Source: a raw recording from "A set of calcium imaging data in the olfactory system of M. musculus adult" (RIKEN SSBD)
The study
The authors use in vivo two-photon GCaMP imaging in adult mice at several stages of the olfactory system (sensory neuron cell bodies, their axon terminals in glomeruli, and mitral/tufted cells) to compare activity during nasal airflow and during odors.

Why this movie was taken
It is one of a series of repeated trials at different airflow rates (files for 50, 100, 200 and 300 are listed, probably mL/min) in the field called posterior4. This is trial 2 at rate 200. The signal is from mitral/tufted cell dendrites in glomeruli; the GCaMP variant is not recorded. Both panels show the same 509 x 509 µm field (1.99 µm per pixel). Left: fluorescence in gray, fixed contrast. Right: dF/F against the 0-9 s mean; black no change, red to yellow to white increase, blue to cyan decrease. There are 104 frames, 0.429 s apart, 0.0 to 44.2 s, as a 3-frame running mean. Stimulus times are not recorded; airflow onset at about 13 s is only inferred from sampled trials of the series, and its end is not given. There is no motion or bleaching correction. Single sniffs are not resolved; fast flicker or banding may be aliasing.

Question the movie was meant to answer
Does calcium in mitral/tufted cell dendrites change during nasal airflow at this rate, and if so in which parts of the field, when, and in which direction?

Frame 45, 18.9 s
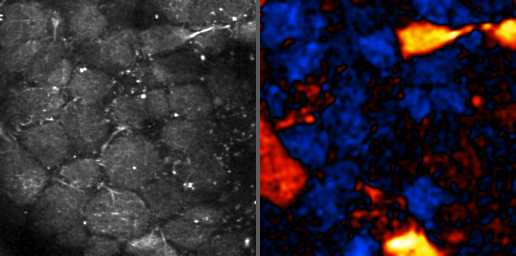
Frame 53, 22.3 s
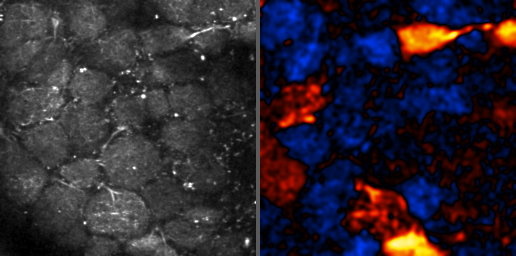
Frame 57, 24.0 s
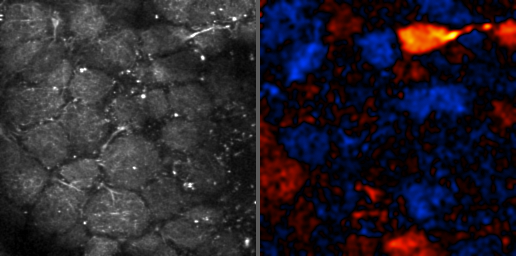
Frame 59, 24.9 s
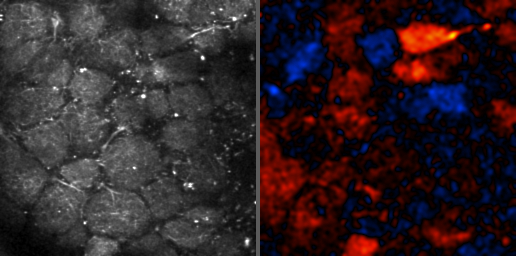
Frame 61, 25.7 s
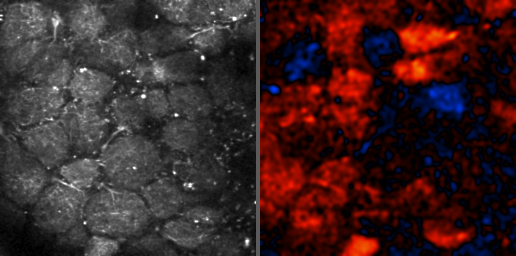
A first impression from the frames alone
The same glomerulus is active through a few strands during airflow but across its whole tuft at onset and afterwards. Seen: at 17.6-24 s the fork and a few crossing strands carry most of the rise, in dF/F and in raw fluorescence. At 13.3 s and 28-32 s the rise instead fills the outline evenly with fine grain. Inference: a subset of sister mitral or tufted cells may be active during sustained flow while the rest are held down, and the whole ensemble joins later. This would be within-channel splitting of output, which is hidden when a glomerulus is averaged as one region. A focus shift could favour thick dendrites, and the roughly horizontal strands could partly reflect fast signal changes sampled line by line.

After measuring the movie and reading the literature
One glomerulus splits into strands during strong airflow
In one input unit of one mouse's smell centre, the whole unit responds when air first enters the nose and again later, but during sustained flow at rate 200 only a fixed set of thin branches stays active, in four of four repeats.

What is missing first: no dendrite here was traced to a cell body, no calcium-independent marker was recorded, and inhibition was not blocked. The split below is seen; its cause is untested.

Mitral and tufted cells sharing a glomerulus receive input from one class of sensory neuron, so a glomerulus is usually averaged as one signal. In one glomerulus of this field that average hides two patterns. At the inferred airflow onset the whole tuft brightens. By about 15 s most is back near baseline. From about 16 s to 24 s a forked dendrite and several crossing strands rise again, while the remaining half stays at 0.05 dF/F against 0.71 for the fork. Later the outline brightens again. Pixel unevenness is 0.22, 1.05 and 0.24 in the three phases. Evenness is approximate: strands lead slightly at onset and after.

The split appears in 4 of 4 rate-200 trials, 23-48 baseline SD in size, with map correlations of 0.81-0.95. A second spatial pattern holds 10% of reproducible signal; single-pattern surrogates with half a pixel of motion give 0.8%. It is not general: 7 of 7 other interpretable discs need one pattern, and one neighbour splits weakly.

Could processing have made it? The 3-frame mean, blur and gamma act alike on interleaved pixels, and strands beat the rest in 24 of 24 scan lines. The ripple, probably aliased sniffing, is in phase in both parts. Other offsets leave the split. A focal-plane signature does rise slightly during flow (0.04-0.09), which counts against me, but inside the glomerulus it correlates -0.18 with the strands.

The interpretation is partly supported. One drive with a fixed scale fails. Equally bright spots fall on both sides, and the split survives removal of the fork. This favours different cells, but brightness is a poor proxy for thickness and the fork is among the strongest parts, so trunk-versus-tuft stays at about one in four. 'Held down' is not shown: in the single rate-300 movie the rest is at -0.10, which fits inhibition or lost tonic input; in the single rate-100 movie both parts stay active, in a slightly different focal plane.

The probable source (Iwata et al. 2017) could not be read. The nearest paper opened, PMC6597857, shows diverse sister tufted cells at cell bodies. New here is the division inside one tuft during airflow, a new case of a known kind. Next: trace strands in a z-stack, and more trials at rates 100 and 300.

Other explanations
1. Trunk versus fine tuft of the same cells. For: the fork is strong. Against: the split survives without the fork (CV 1.01, second pattern 9%) and equally bright spots differ. Brightness is only a stand-in for thickness, so this is about 27% and not excluded.

2. Focus or movement. For: a focal-plane signature projects 0.04-0.09 during flow and about 0 after, a time course matching the strands. Against: inside the glomerulus that signature correlates -0.18 with the strand map and, together with baseline gain, explains 10% of it; lateral drift persists after the strands fade; surrogates fail. The signature uses one movie that also differs in activity, so it is an imperfect test. About 4%.

3. Scan aliasing and 3-frame averaging. Three peaks about 3 s apart with phase sliding over rows (2.96 to 1.96 rad over 30 rows) suggest aliased sniffing. Against: strands beat the rest in 24 of 24 lines in each rate-200 trial, and strand and rest ripples are in phase at lag 0. About 2%.

4. Dendrites of a neighbouring glomerulus or passing through. Strands rise with the tuft at onset and stay within its outline. About 2%.

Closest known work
Nearest: PMC6597857 (opened): inhalation-linked imaging with diverse dynamics among sister tufted cells of one glomerulus, seen in cell bodies; sTCs responded to clean air in 9.5% of cells and MCs in 0%, and both could be suppressed by clean air. Left as new here: the division seen among structures inside one tuft, evoked by airflow, in 4 of 4 rate-200 trials, with a suggested rate dependence.

- PMC5890244 (opened): sister M/T cells of the M72 glomerulus give diverse, concentration-dependent excitation and inhibition; it cites Dhawale et al. for sister diversity. Differs: spikes and odours.
- PMC11908152 (opened): M/T glomeruli rise then fall with odour concentration. Differs: whole-glomerulus averages.
- PMC8059884 (opened): glutamate input matches M/T calcium in the same glomerulus, with little evidence for inhibition causing suppression. This speaks against assuming inhibition here.
- PMC3027679 (opened): nasal flow rate changes unit firing patterns in rat bulb. Differs: no glomerular identity.
- PMC6175855 (opened): few mitral cells respond to optogenetic drive of one glomerulus. Differs in stimulus.
- PMC13116878, PMC12506969 (opened): airflow at the level of whole glomeruli or behaviour.
- PMC6596515: not available.

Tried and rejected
- Movement or focus as main cause: not supported; the small focal-plane projection during flow is the one measurement for it.
- Scan-line aliasing or sniff-phase difference between the parts: not supported (row-matched; lag 0).
- Detector offset creating the split: rejected.
- A single pixel weighting for all phases (the reader's own refutation test): rejected by cross-validated SVD with rank-1 surrogates.
- Split as a general property of the field: not supported. Second component is 2.0% or less in 7 of 7 interpretable discs; 3 further discs were dim or straddled borders. One neighbour has a weak version (4.5%).
- Horizontal bias of strands as artefact: the baseline image has the same bias.
- Pure brightness effect: not supported.

